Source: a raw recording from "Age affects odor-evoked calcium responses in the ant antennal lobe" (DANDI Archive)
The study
The authors image odour responses in the antennal lobe of living clonal raider ants (Ooceraea biroi) about two weeks old (nurse-like) or two months old (forager-like), to ask whether odour coding differs with age. Ants received five general odorants or two alarm pheromones, at 3% or 48% in paraffin oil, or the oil alone.

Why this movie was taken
It is one recording of that collection, not chosen for what it shows: a 15-day-old worker given 3% ethanol, a general odorant. GCaMP6s, in Orco-positive olfactory sensory neurons (line B; ie1-DsRed, ObirOrco-QF2, 15xQUAS-GCaMP6s), reports calcium in their axons in the glomeruli. Two-photon, right lobe; up is lateral, right anterior. Top row: mean of 4 planes 25-70 µm deep; bottom row: 4 planes 85-130 µm; other planes are not shown. Left: fluorescence, contrast set per row. Right: change from the first 3 volumes (dark grey none, brighter a rise, black a fall). 40 volumes, 1.21 s apart, 0-47.18 s; odour triggered 2.4-7.4 s. Pixel 0.385 µm. Aligned in x and y only: depth shifts can give flicker or lobe-wide mottling, and bleaching can give slow dimming.

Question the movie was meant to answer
Does calcium in the glomeruli change around the ethanol stimulus, and if so where, when and for how long?

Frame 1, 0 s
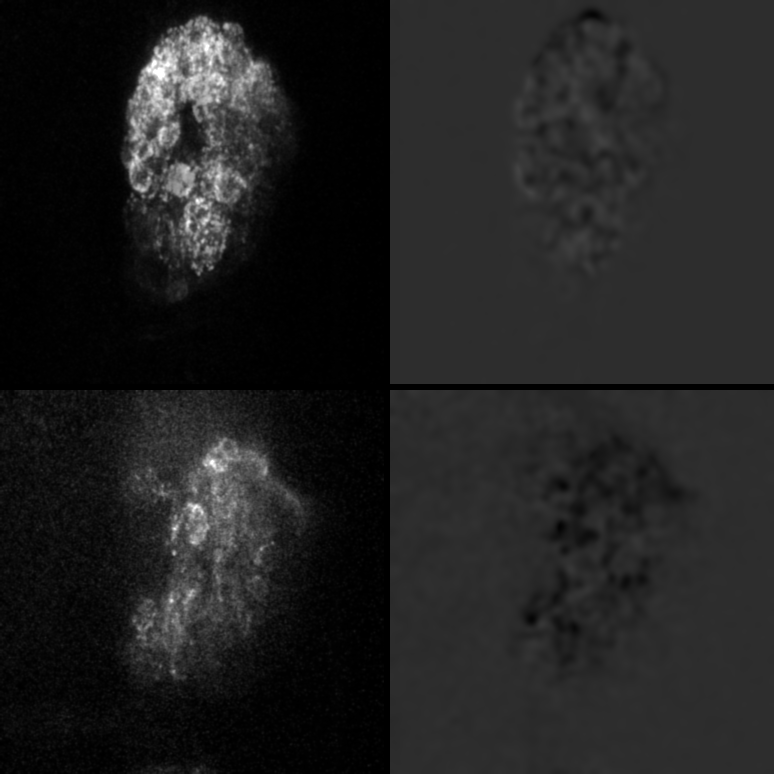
The olfactory sensory neurons of this ant's right antennal lobe are at rest, about 2.4 s before the ethanol trigger. Their cell bodies sit in the antenna; what is labelled here is their axon terminals, which gather into glomeruli and synapse onto projection neurons and local interneurons. In insects generally, neurons with the same odorant receptor, each partnered with Orco, converge on one or a few glomeruli. An odorant that opens those channels drives spikes, calcium enters the terminals, and GCaMP6s brightens, so a response should fill whole glomeruli. Clonal raider ants have roughly 500, so the question is which few, if any, 3% ethanol recruits.

Resting fluorescence already outlines rounded, closely packed glomeruli in the shallow planes, several with brighter rims where terminals are probably densest, around an unlabelled core. The deeper planes show fewer glomeruli and long strands, probably axon bundles. Brightness here reflects indicator amount and axon density as well as calcium, so bright glomeruli are not necessarily active.

The change map shows no glomerulus-shaped rise. The deep tissue is patchily below baseline, but this volume is itself part of the baseline, and scattered spots more likely reflect a small depth shift than falling calcium.

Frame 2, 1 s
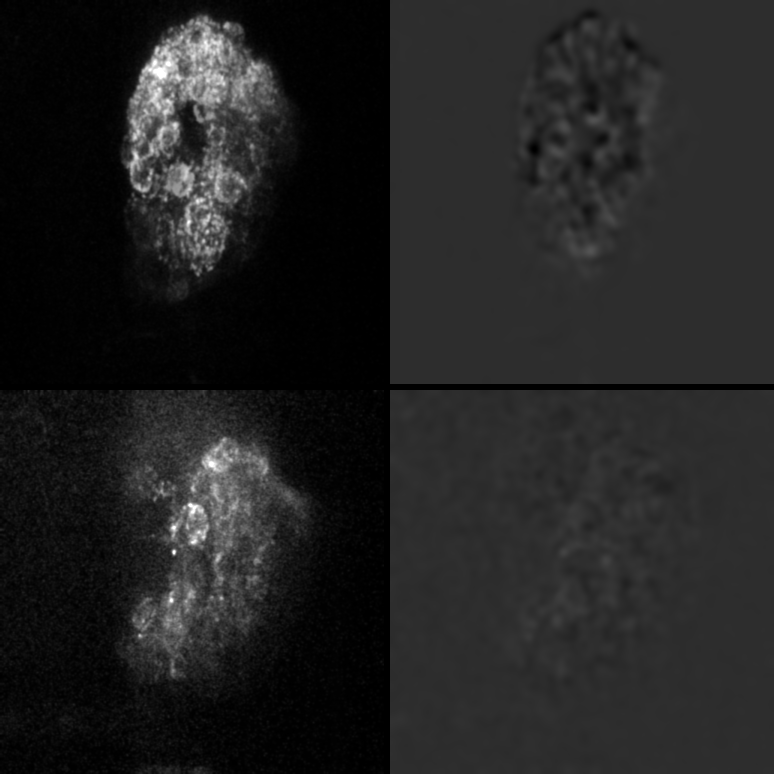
The sensory axons are still at rest, about 1.2 s before the trigger, and no glomerulus shows a calcium rise. The deep terminals that read below baseline at 0 s are now back near it, while the shallow glomeruli have turned more mottled, with small dark spots beside faint bright ones and a slight brightening at the medial end of the shallow lobe. These patches are smaller than glomeruli or cut across them, whereas terminals driven through one receptor should brighten together. A small depth shift of the brain, moving fine axon clusters in and out of the imaged planes, is the likelier cause, although weak spontaneous firing cannot be excluded.

This volume also belongs to the baseline, so the flicker gives a noise floor: an ethanol response should fill a glomerulus and persist over several volumes.

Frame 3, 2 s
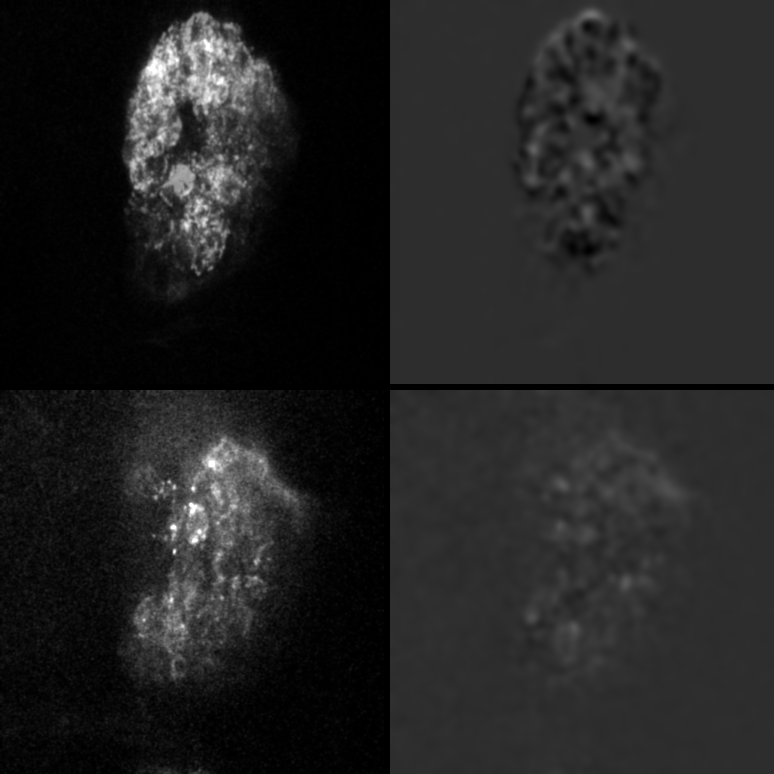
The sensory axons show no recognisable ethanol response as this volume begins, at about the moment of the trigger; odour probably has yet to reach the antenna, and GCaMP6s needs time to brighten. What changes is which part of each glomerulus is being sampled. Several shallow glomeruli that showed bright rims at 1 s have lost them. One just medial to the unlabelled core now looks evenly filled, but its brightness is a flat plateau, so one of the averaged planes has probably reached the detector's ceiling there; neither its internal structure nor a calcium rise in it can be read. The medial end of the shallow lobe has gone from slightly above baseline to clearly below it, while fine spots and an anterior strand brighten in the deep tissue. Rises and falls side by side, with altered anatomy, favour a depth shift over firing.

This volume completes the baseline, which therefore blends slightly different depths. Some sign reversals are built in, because deviations of the three volumes from their own mean must cancel.

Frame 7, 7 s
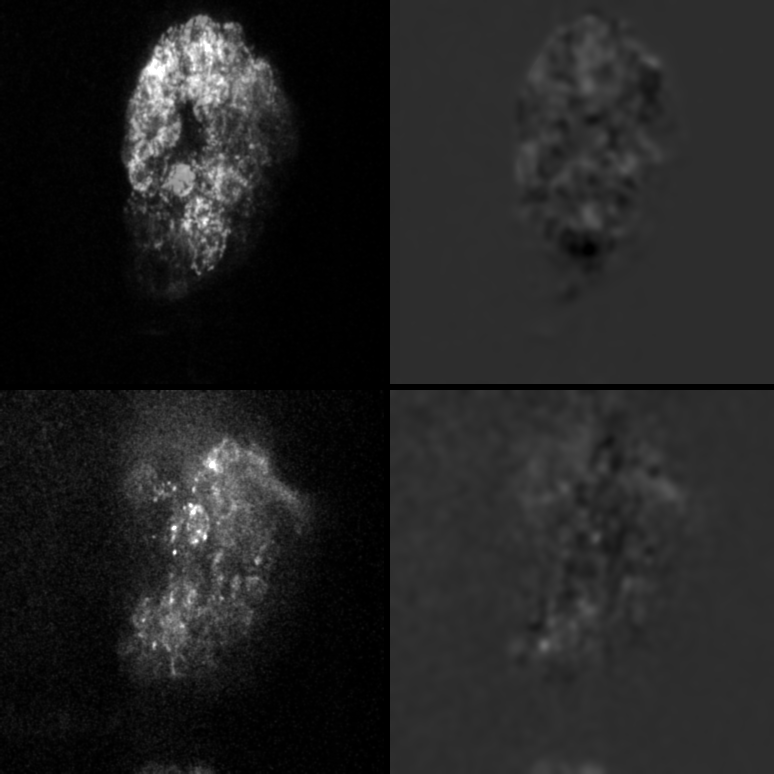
The sensory axons have now had almost the whole ethanol pulse, and no glomerulus fills with a sustained calcium rise. Terminals across the lateral third of the shallow lobe do brighten together, by about 7% at 5 s and 5% at 6 and 7 s, after staying near baseline at 4 s. The timing fits odour arrival, and a second 3% ethanol recording from this ant shows a similar rise of about 6% at 5 s. It could be weak activity spread over many receptor classes, but it follows no glomerular borders, and a movement locked to the odour valve is not excluded. The dimming at the medial end was already present at trigger onset, so it is poor evidence for suppression.

A second candidate is deep, near the medial end, where a spot about 5 µm across jumps to 40% above baseline at 5 s and is still about 30% above at 7 s. Its abrupt onset could mark a few responding axons. However, it is smaller than the neighbouring glomeruli, borders a dark spot and is absent from the second ethanol recording, while more lateral deep axons dim and their strands blur. A bright axon cluster shifting into the planes remains at least as likely.

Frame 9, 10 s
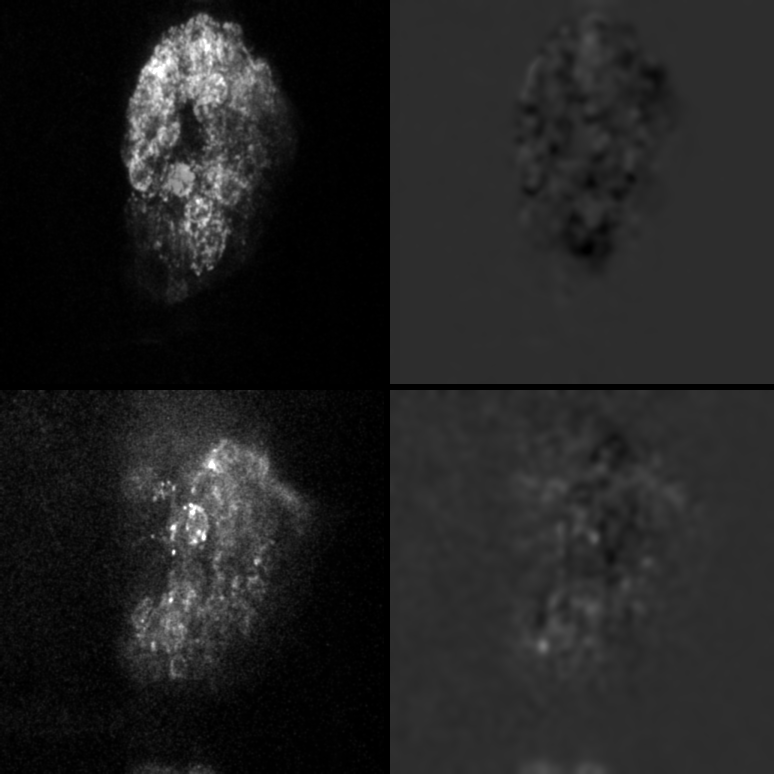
The sensory axons are now just over two seconds past the end of the ethanol trigger, and no glomerulus has switched on or shown an off-response. The broad lateral rise of the shallow terminals has ended: it is nearly gone at 8 s and about 2% below baseline at 10 s, and the dimming at the medial end has spread. The end of a weak odour response could contribute, but the tissue itself also looks different: rounded outlines sharpen lateral to the unlabelled core and in the medial cluster, where axons looked streaked before. Small movement of the brain, changing the sampled depth, therefore explains most of this better than axons falling silent together, although a weak decrease could be hidden in it.

The deep medial candidate weakens as a response. Its spot blurs into a broader, fainter patch at 8 s, about 20% above baseline, then is compact again at 10 s at about 35%, after odour. That rebound fits shifting sampling of a bright axon cluster better than GCaMP6s decay, though slow activity there is not excluded.

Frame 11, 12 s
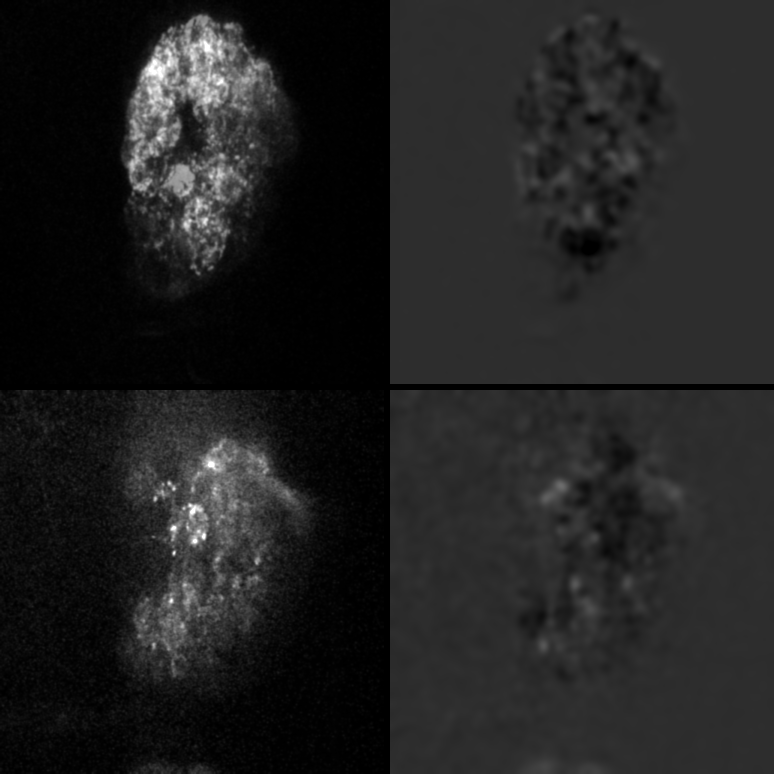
The sensory axons show no glomerulus-filling or clearly delayed ethanol response by 12 s, almost five seconds after the trigger ended; the swings still look like movement. The shallow medial dimming largely lifts at 11 s and returns strongly at 12 s. Repeated suppression and recovery of many receptor classes without odour is unlikely at that pace. The 12 s state also resembles 2 s: the glomerulus just medial to the unlabelled core is again a flat, probably clipped plateau, ringed outlines nearby blur, the medial end is dark and the deep anterior strand reads bright. The brain has probably returned to a similar depth.

In the deep tissue, a small punctate axon cluster at the posterolateral edge brightens through 11 and 12 s. Late local calcium is possible, but the adjacent central axons dim together as it rises, so shifting sampling is likelier. The earlier deep medial spot has fallen to about 18% above baseline, beside a deepening dark patch. Its decline from 40% since 5 s is in the direction a decaying response would take, but too uneven to separate from shifting sampling.

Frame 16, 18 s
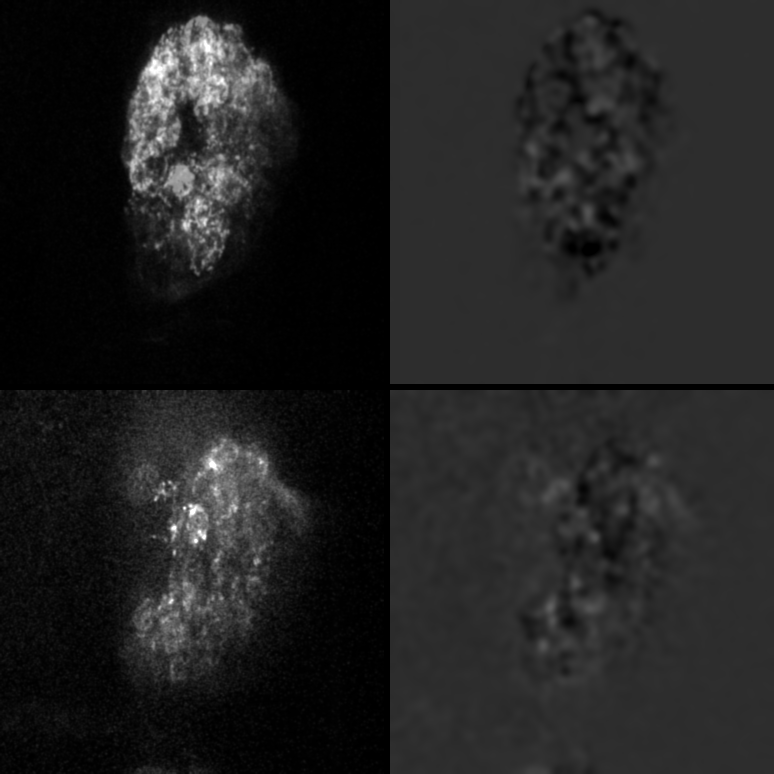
The sensory axons still show no recognisable ethanol response more than ten seconds after the pulse. No glomerulus fills and then decays, so a delayed response or slow rebound spanning a whole receptor class looks increasingly unlikely, at least in the planes shown.

The deep pattern of 12 s largely holds: central axons stay below baseline while the anterior strand and the posterolateral punctate cluster stay above it, the cluster fading somewhat by 18 s. Bleaching alone would not brighten any axons, and calcium in several separate bundles has no obvious reason to hold these opposite offsets together. A brain resting slightly off its baseline depth does both, and the rounded outline of a glomerulus behind the punctate cluster is now clearer, as if newly sectioned. Near the deep medial end, bright and dark spots trade places within single volumes, and the earlier candidate's position wavers between about 15 and 25% above baseline. A slow, noisy decay is possible, but shifting sampling still covers it.

The shallow medial dimming eases at 16 s and returns, again unlike sustained suppression.

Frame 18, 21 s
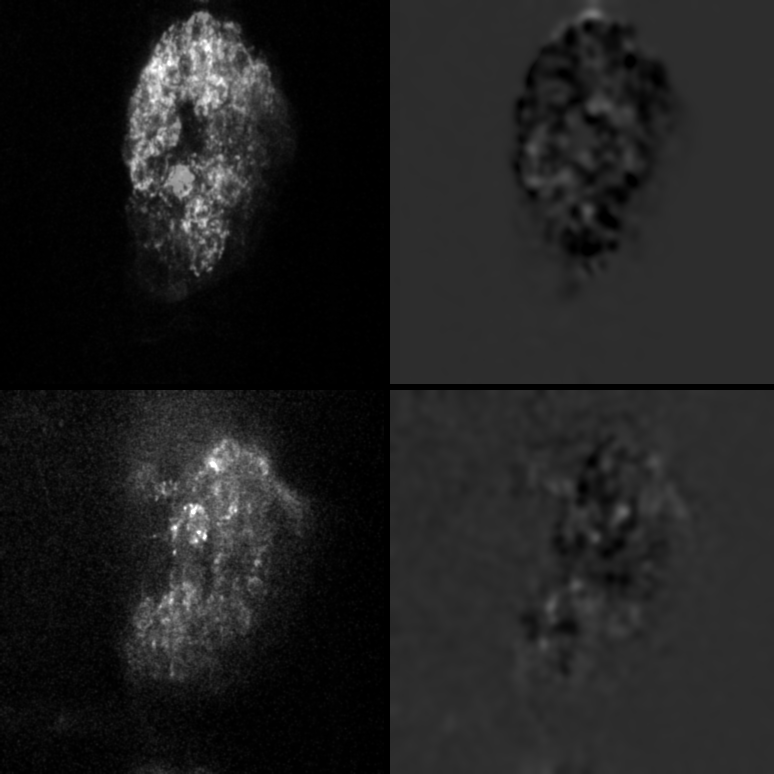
The sensory axons still show no glomerulus-filling calcium rise about 13 s after the pulse; the new change is lobe-wide dimming that is probably mechanical. By 21 s shallow terminals fall below baseline along both the anterior and posterior margins and across the lateral half, while a thin rim at the lateral tip rises. Neurons falling silent would dim glomeruli according to receptor identity, not trace the outline of the lobe. A small displacement or tilt of the brain would produce this paired edge gain and loss; bleaching may add to the dimming but is too slow to explain its onset within one volume.

Deep axons change at the same time. The anterior strand peaks at 19 s and weakens by 21 s, and the posterolateral punctate cluster fades as the glomerulus behind it blurs, supporting the depth-shift reading of both. A central spot persists and strengthens by 21 s, but it is smaller than a glomerulus and flanked by dark spots, so local late activity is only a weak possibility.

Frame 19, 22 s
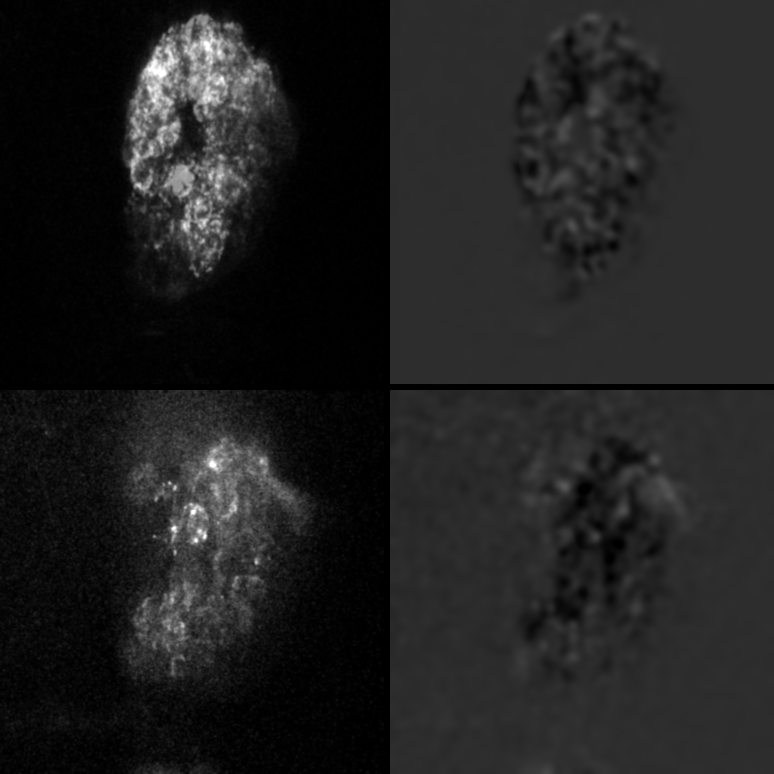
The sensory axons still show no glomerulus-filling calcium rise nearly 15 s after the pulse; the brain has probably shifted depth again. Shallow terminals regain much of the brightness they lost at 21 s, especially toward the medial end, and the thin rim at the lateral tip fades with them. This paired reversal within one volume fits a displaced lobe moving back; bleaching would not reverse.

The deep axons do the opposite, dimming more widely, including a central column and a band at the lateral end, while a broad patch beside the anterior strand brightens. Anatomy changes too: curved glomerular outlines sharpen toward the medial end, and the rounded one behind the posterolateral punctate cluster reappears. Firing would not redraw outlines, so these axons are more likely being sectioned differently than silenced. The central deep spot from 21 s shrinks and weakens, and the deep medial bright spots vanish, leaving little case for late local activity there.

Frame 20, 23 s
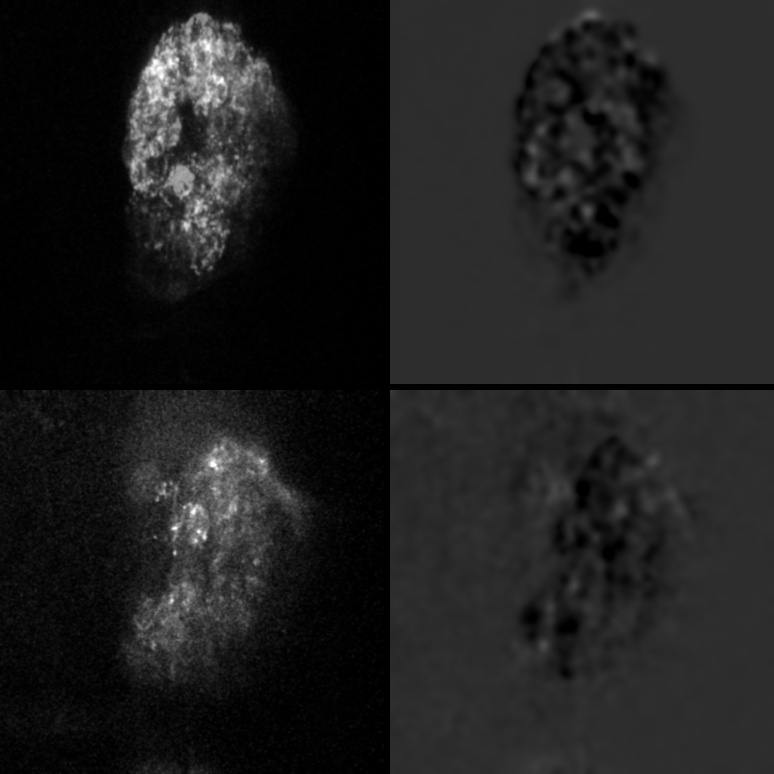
The sensory axons again show no glomerulus filling with calcium, now about 16 s after the pulse, and the brain appears to have swung back toward its 21 s position. Shallow terminals at the medial end and along the neighbouring anterior margin drop well below baseline, undoing the recovery of one volume earlier, while the thin rim at the lateral tip reappears. That rim has now come, gone and returned with the dimming, which fits repeated displacement of the lobe better than receptor classes being silenced and released together.

The deep axons support this: the curved outlines toward the medial end and the rounded glomerulus behind the punctate cluster blur again, and the patch beside the anterior strand shrinks to a faint streak. The deep lateral end dims further, the central axons stay about 10% below baseline, and two compact dark patches deepen near the medial end. Local calcium decreases there cannot be excluded, but they appear just as the sectioned anatomy changes, so they are weak evidence for late inhibition.

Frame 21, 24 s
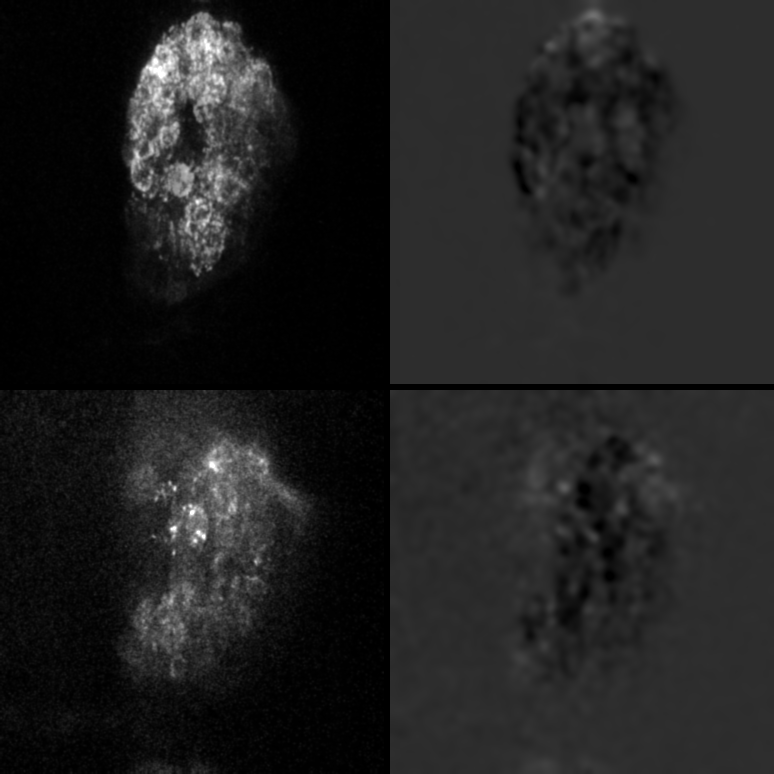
The sensory axons show no calcium rise filling a glomerulus about 17 s after the pulse; the brain has probably moved again. Shallow terminals at the medial end recover most of the brightness they had lost at 23 s, within one volume. Their anatomy changes too, returning toward that of the first two volumes: the glomerulus just medial to the unlabelled core loses its flat plateau and shows structure, and the cluster beyond it turns from speckled to ringed, as if cut nearer its middle. A thin dark line deepens along the posterior margin, which fits an edge displacement better than inhibition of particular receptor classes.

The lateral rim stays bright while the medial end recovers, so the rim and medial dimming are not as tightly coupled as I suggested at 23 s. Tilt or deformation is more plausible than a swing between two fixed positions.

Deep curved outlines toward the medial end reappear, and the two compact dark patches there weaken, removing most of the case for late inhibition. Central axons stay dim, at about 9% below baseline, again alongside altered sectioning.

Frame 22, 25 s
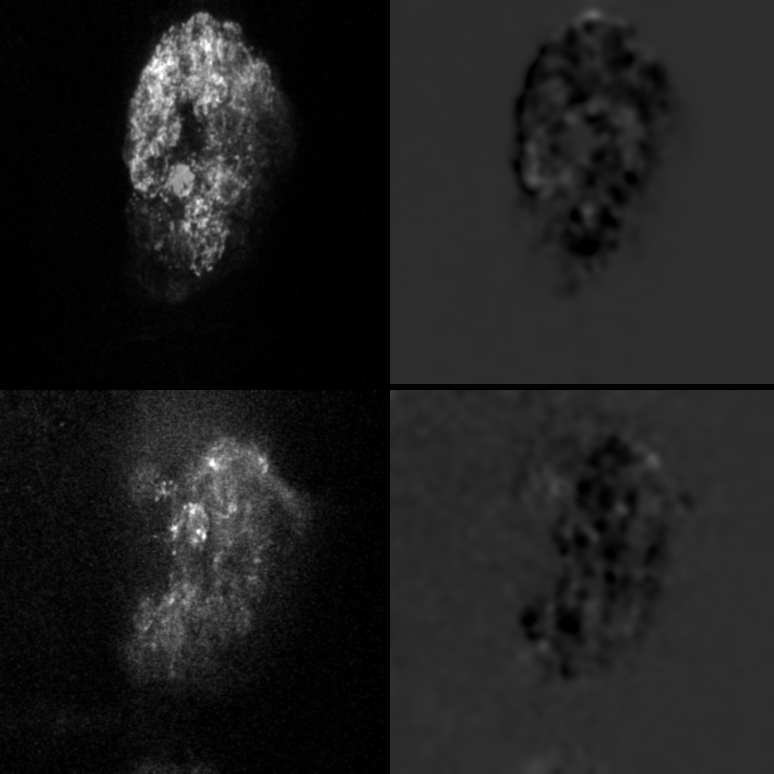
The sensory axons show no glomerulus-filling calcium response about 18 s after the pulse; the brain has probably moved back toward its 23 s position. The glomerulus just medial to the unlabelled core is again an even plateau, which marks different sectioning; because its signal is probably at the detector's ceiling, its steady level cannot show whether its terminals are active. The medial cluster loses its ringed outline and drops well below baseline around one brighter spot. Along the posterior margin, a thin dark edge now borders a brighter inner band, as an edge displacement would produce.

Deep axons follow: curved outlines toward the medial end blur, the two compact dark patches return, and the patch beside the anterior strand fades.

Medial dimming has now alternated with recovery volume by volume since 21 s, with anatomy changing alongside. That is hard to reconcile with sustained inhibition. Body movements such as haemolymph pumping or muscle contraction could drive it, but at 1.21 s per volume a faster rhythm would be undersampled, so its true period is unknown.

